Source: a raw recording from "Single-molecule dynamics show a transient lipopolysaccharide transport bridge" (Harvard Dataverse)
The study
The authors label one subunit at a time (LptA, B, C, D or E) of the machine that carries LPS from the inner to the outer membrane, and film it in bacteria (inferred to be live Escherichia coli) by TIRF, which lights only the cell side next to the coverslip.

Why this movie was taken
It is one of many recordings of labelled LptB, the cytoplasmic ATPase of the inner-membrane complex, made with an LPS-synthesis (LpxC) inhibitor and in untreated controls. The 0.5 s interval matches the dataset's spot-lifetime recordings. This one is treated (from the file name; compound, dose and duration unknown). Grey is LptB fluorescence; tag and dye are unknown and cell outlines are not shown. Shown are the first 150 of 400 frames, 0.50 s apart (0 to 74.8 s), with no stimulus during filming. The view is a spot-rich 30.7 µm crop, 0.080 µm per pixel, lightly smoothed, static background subtracted, fixed contrast with the brightest objects saturated, no bleach or drift correction. Spots can also vanish by bleaching, blinking or leaving the lit zone; some may be dye on the glass. Brightness and spot counts are not comparable between movies.

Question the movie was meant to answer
When LPS synthesis is inhibited, how does labelled LptB behave over time, and how long do its spots last, compared with untreated cells?

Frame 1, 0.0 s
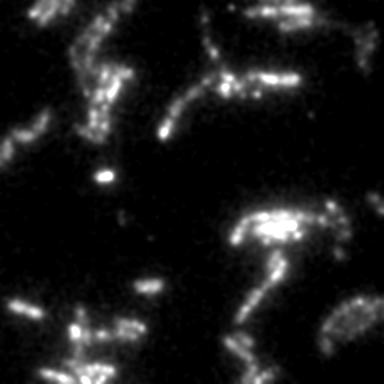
LptB is the cytoplasmic ATPase of the LPS export machine. Two copies sit beneath LptF and LptG in the inner membrane, and their ATP cycle lifts LPS out of the membrane and pushes it through LptC and a bridge of LptA to LptD/E in the outer membrane. A bridged complex is tethered to both membranes and should barely move, whereas an unbridged LptB2FGC complex can diffuse in the inner membrane. LpxC makes the first committed step of LPS synthesis, so inhibiting it starves the transporter of cargo. The movie asks whether LptB then stays in place or becomes mobile, and how long its spots last.

At this first moment LptB is abundant in the lit part of the cells. It traces short rods about 2–3 µm long, longer curved cells or chains, and one broad body with a slightly brighter rim, perhaps a swollen cell or several side by side. Within many of them LptB is uneven, with beads and patches on a dimmer haze, as expected if many complexes overlap at the membrane. The saturated clump is too dense to resolve and may be piled-up cells or aggregated label. One frame cannot separate bridged from diffusing LptB, nor show what the inhibitor changed.

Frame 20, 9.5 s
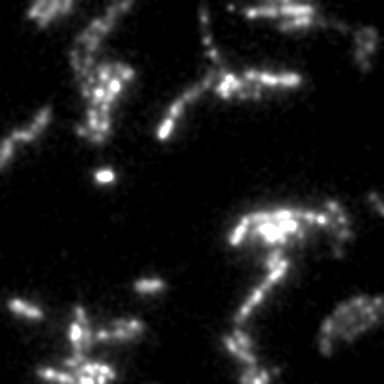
LptB is redistributing within cells that themselves hold still, so at least part of this pool is not locked in place. In the slender rod below the saturated clump, LptB is fairly even for the first 3 s; a bright focus then appears partway along from about 3.5 s and slides roughly 0.4 µm toward the clump by 9.5 s. In the upper-left cell group, an elongated patch gives way to separate foci. The arched cell over the clump also reshuffles its beads, ending with a bright one toward its far end.

Such changes over seconds fit LptB complexes diffusing in the inner membrane and meeting or pausing. The sliding focus lasts for seconds yet moves, which suits a slow cluster better than a firmly anchored bridge. Bleaching could also expose foci by thinning the haze, and overlapping molecules can mimic a pause. The clump's interior changes shape too, making a wholly rigid aggregate less likely, although saturation limits that reading. Without the untreated control, this mobility cannot be credited to LpxC inhibition.

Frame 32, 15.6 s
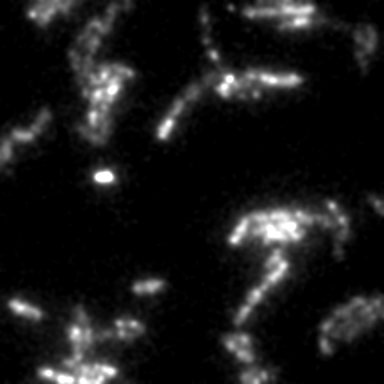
LptB keeps exchanging between positions while the cells stay put, and the new detail is that its foci differ in lifetime. The bright bead near the far end of the arched cell is largely gone within a second, and weaker beads appear nearby over the next few seconds. In the slender rod, the focus partway along is lost between about 11 and 13 s; one re-forms nearby at 13.6 s and has shifted a few tenths of a micrometre toward the clump by 15.6 s. In the isolated rod farther from the clump, LptB gathers near mid-body by about 11 s and that focus slides some 0.5 µm toward one end by 15.6 s, with no visible neighbour to confuse it.

A brief focus is what a few freely diffusing LptB2FGC complexes would give if they overlapped by chance; in other work the inner-membrane protein TonB roams a patch about 0.27 µm in radius [PMC5147803]. The sliding foci last longer but move, so they are probably slow clusters rather than fixed bridges.

The clump's saturated core breaks up into smaller patches, strengthening the case that part of its LptB is mobile, though bleaching probably contributes. The small isolated bright body barely changes, so it could be immobile aggregate or a very dense cell.

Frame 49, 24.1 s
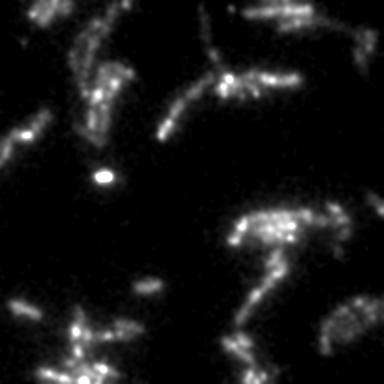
Two LptB behaviours now separate more clearly: a reshuffling background, and foci that hold position for many seconds. As the clump's saturated core dims, a focus at its side stays within about 0.1 µm of one place from about 17 to 24 s, joined by a second just below it by 22.6 s. The paired foci where the upper cells meet also persist throughout. A freely diffusing inner-membrane complex would probably have wandered off over this time, so these LptB molecules are likely held, perhaps in bridges to LptD/E, though aggregates or dye on the glass would also stay put.

In the slender rod, the midway focus first creeps about 0.3 µm toward the clump and blurs into its surroundings near 18.6 s. From 20 s a focus is distinct again about 0.3 µm back, and now it stays there for some 4 s. The same cluster may wander and then pause, or one group may have replaced another.

The clump and several short rods are dimmer overall, most simply through bleaching, which helps static foci stand out; it need not mean more LptB is being captured.

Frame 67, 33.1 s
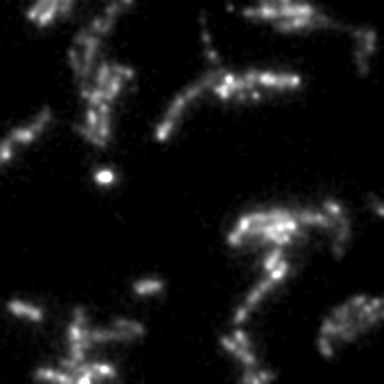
LptB foci are now ending at different times while the cells hold still, so being held looks temporary for some molecules and long for others. In the slender rod, the midway focus fades by 26–27 s and does not clearly return, leaving a more even line. Near the rod's clump-facing end, a new focus flares at about 26 s, holds its place for some 4 s and then loosens; the bright spot just below it, where LptB has been dense since the start, also brightens and is still there at 33 s.

The focus at the clump's side has now stayed put for about 16 s, but its neighbour just below is lost within 3 s. The bright foci in the upper-left group also disperse by about 27 s.

The isolated rod nearer the clump shows mobility without neighbours to confuse it: LptB gathers near both ends at 26–27 s, only near the clump-facing end by 28 s, around mid-body near 30 s, and toward that end again by 32 s.

Loss of a focus could mean that a bridge came apart and released LptB2FGC to diffuse, but bleaching of a few dyes would look the same. The new foci cannot be bleaching alone; arrival, chance overlap or recovery of dark dyes must contribute.

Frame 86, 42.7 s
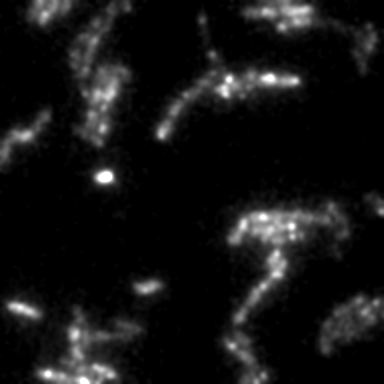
LptB in the clump now shows a range of lifetimes side by side. The side focus, in place since about 17 s, is still there at 42.7 s. Beside it, LptB forms a short bar at 34.6 s and a row of three foci at 36.1 s; the middle one is lost by about 39.7 s, whereas the innermost flickers at one site until at least 42 s. Another focus lights up on the clump's upper edge by 42.7 s.

Under the same illumination, the brief neighbours are more likely mobile LptB2FGC complexes overlapping or pausing than molecules that all bleached early, though bleaching is random. The long-lived focus fits a bridged complex, but an aggregate or glass-bound dye would also last.

Just below it, LptB gathers again by 41.2 s, near the site lost earlier; this may be rebinding or chance. The lower focus in the slender rod and the pair where the upper cells meet also persist, so lasting retention is not confined to the clump. At the slender rod's clump-facing tip, LptB brightens from about 34 to 39 s and then fades, a shorter stay in the same cell.

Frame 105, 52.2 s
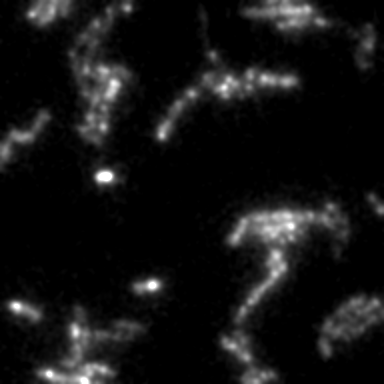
LptB is gathering into foci inside small, isolated rods, again good evidence that part of it is mobile. In the two short, separate rods toward the lower left, LptB is spread along the body at 42.7 s. In the rod nearer the clump it gathers at mid-body by 46 s and then sits about 0.3 µm toward the clump-facing end through 52.2 s. In the other, it favours one half from about 44 s and forms a bright focus near the end facing away from the clump from 48 s. With no visible neighbour to overlap and no matching gain in total signal, complexes probably converged there by diffusion or were briefly captured.

In the slender rod, LptB lights up at the clump-facing tip from about 46 s, drifts a few tenths of a micrometre, and is dimmer by 52.2 s, fitting a slowed, unanchored cluster better than a fixed bridge.

The clump's side focus nearly disappears at 44.2 s, while a focus about as bright shines some 0.6 µm inward, and within a second it is back at the same site and level. This could be blinking, a brief slip away and back, or rebinding, so it need not be one unbroken bridge. The site just below it stays occupied, with flicker, through 52.2 s.

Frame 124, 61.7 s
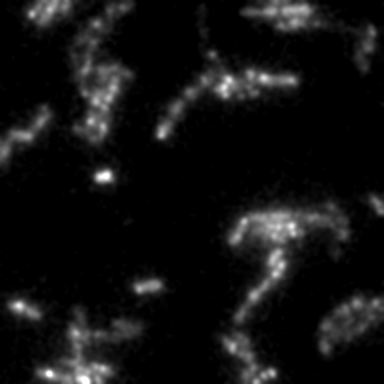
LptB's gathering in the isolated rods proves short-lived in one and longer-lived in the other, so capture, if that is what it is, has no single duration. In the rod nearer the clump, the focus weakens after 54 s and leaves an even bar by about 57 s, with roughly a third of the rod's signal lost; a focus flares near the same place at 60.2 s and is gone 1.5 s later. The whole rod brightens with that flare, so besides meeting and parting, LptB probably came round from the unlit side of the cell, or dark dyes switched back on.

In the rod beyond it, LptB stays concentrated near one end, despite some flicker, and its position now varies by no more than about 0.1 µm. A weaker focus in the opposite half travels about 0.5 µm toward it between 58 and 60 s, so held and mobile LptB appear together in one small cell.

In the slender rod, LptB brightens again at the clump-facing tip at 53.7 s, then fades by 57.2 s as a focus forms partway along. That focus shifts about 0.4 µm away from the clump by 60 s and weakens, so it is no fixed site.

The clump's side focus persists, while the site just below it, occupied since about 41 s, is brightest near 55–57 s and is lost within about a second at 58 s.

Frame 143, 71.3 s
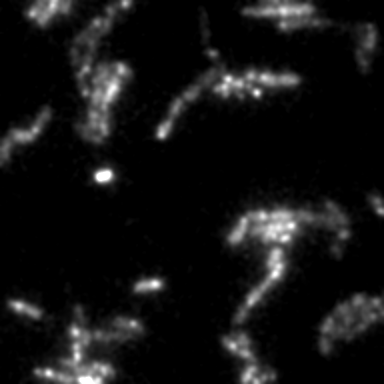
LptB goes on exchanging between foci and a diffuse pool, with no sign of the system settling. In the upper-left group, paired foci near the lower end last until about 68 s and then weaken, while LptB farther up builds into an elongated patch by 71.3 s; a focus at its upper edge shows only at 68.3 s. This local gain amid loss fits mobile LptB2FGC meeting or being briefly captured better than bleaching alone, although overlapping cells make chance coincidence likely.

The isolated rods show both behaviours. In the one nearer the clump, LptB forms two foci at 63.3 s, evens out, then gathers at the clump-facing end from about 68 s. In the other, the focus near one end dims slightly but keeps its place within about 0.1 µm, so it has now lasted more than 20 s. LptB there is probably held, by a bridge or some other attachment, or the dye is stuck to the glass.

In the slender rod, the midway focus brightens near 65 s and lies about 0.5 µm farther from the clump by 70 s, so it wanders rather than marking one site.

The small bright body flickers by about a tenth around a steady level and keeps its shape, so it still could be inert aggregate or a dense cell.

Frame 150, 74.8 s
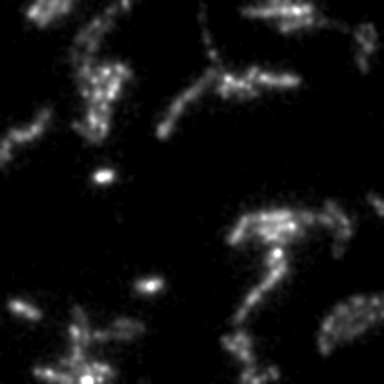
LptB repeatedly lights up one site at the slender rod's clump-facing tip: a bright focus there near 70 s has faded by 71.8 s, none is distinct at 72.3 s, and a compact bright one is back in the same place at 72.8 s and stays, with only a slight dip, to 74.8 s. This tip also brightened near 36, 47 and 54 s, so the pole may briefly capture complexes. A gap of about a second followed by return to the same spot fits blinking of held molecules or rapid rebinding better than one steady bridge, and a dye stuck to the glass there remains possible.

The clump's side focus persists, while a bright focus about 1 µm from it, lower in the clump, is lost within 0.5 s of 71.3 s. In the isolated rod nearer the clump, LptB is shared between both halves at 72 s, then gathers nearer mid-body by 74.8 s, while the focus near one end of the other rod still holds its place.

Over 75 s, under LpxC inhibition, LptB thus shows both fast turnover and lasting foci. Whether inhibition shifts that balance needs untreated cells and bleaching-corrected lifetimes.

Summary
LptB is the ATPase beneath LptF and LptG. Its ATP cycle extracts LPS and pushes it along LptC and the LptA bridge to LptD/E. Bridged complexes should be held in place, while unbridged ones can diffuse in the inner membrane. Over 74.8 s the cells kept their positions and outlines while LptB rearranged inside them. Foci appeared and dispersed by 9.5 s, and the clump's saturated core broke up by 15.6 s and dimmed, probably partly through bleaching. From about 17 s a focus at the clump's side stayed within about 0.1 µm of one site to 74.8 s, apart from near-disappearance at 44.2 s; a focus where the upper cells meet lasted the whole excerpt. Their neighbours lasted from under a second to about 17 s. In the isolated rod nearer the clump, LptB gathered and dispersed repeatedly. In the other, a focus slid about 0.5 µm at 11–16 s, and another near one end, formed by 48 s, was still in place at 74.8 s. The slender rod's tip brightened near 36, 47, 54, 70 and 73–75 s. Together these fit a mobile pool with some complexes held, but bridging itself was not seen.

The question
This movie answers only partly. Under LpxC inhibition, LptB behaves as a mixed population. Redistribution in the isolated rods shows that some is probably mobile, and the clump's side focus that some signal is long-lived at one place. Visible foci last from under a second to at least 75 s, but crowding, blinking and bleaching stop these times from being binding lifetimes. Aggregates or glass-bound dye could explain lasting spots.

Two untreated recordings from the dataset also show both brief spots and spots lasting over 20 s, so neither behaviour is peculiar to treatment. Their LptB looks more punctate: changing signal makes up about 45% of the variation in the spot pattern, against 16–19% in four treated recordings, yet it turns over at a similar pace (its correlation halves between 0.5 and 2 s in both). Fewer distinct spots over a steadier haze would fit fewer bridges, since LptA and LptD are lost from cells given an LpxC inhibitor in other work [PMC8727689]. But labelling density, cell packing and contrast also differ, so these recordings do not show that inhibition changed mobility or lifetime.

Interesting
First, the slender rod's clump-facing tip lights up repeatedly. The pole may briefly capture LptB, or held molecules may blink. Confidence is low; map recurrence against cell outlines at sparse labelling, with fixed-cell blinking controls.

Second, a midway focus in that rod comes and goes but does not mark one site: it wanders over about 1 µm, and stops short of a stretch poor in LptB. Other weak foci stay on the far side of that stretch, which could be a septum or the junction of two cells. The wandering is fairly certain, the boundary is not. Membrane dye, or two-colour imaging with FtsZ, would test it.

Third, the broad body keeps a punctate, slightly brighter-rimmed LptB pattern throughout. It could be a swollen cell, since LpxC inhibitors make E. coli shorter and wider in other work [PMC10998244], or several adjacent cells. Broad, spot-filled patches also occur in the untreated recordings, which favours crowding. Confidence is low; membrane dye and phase contrast, with and without inhibitor, would tell.

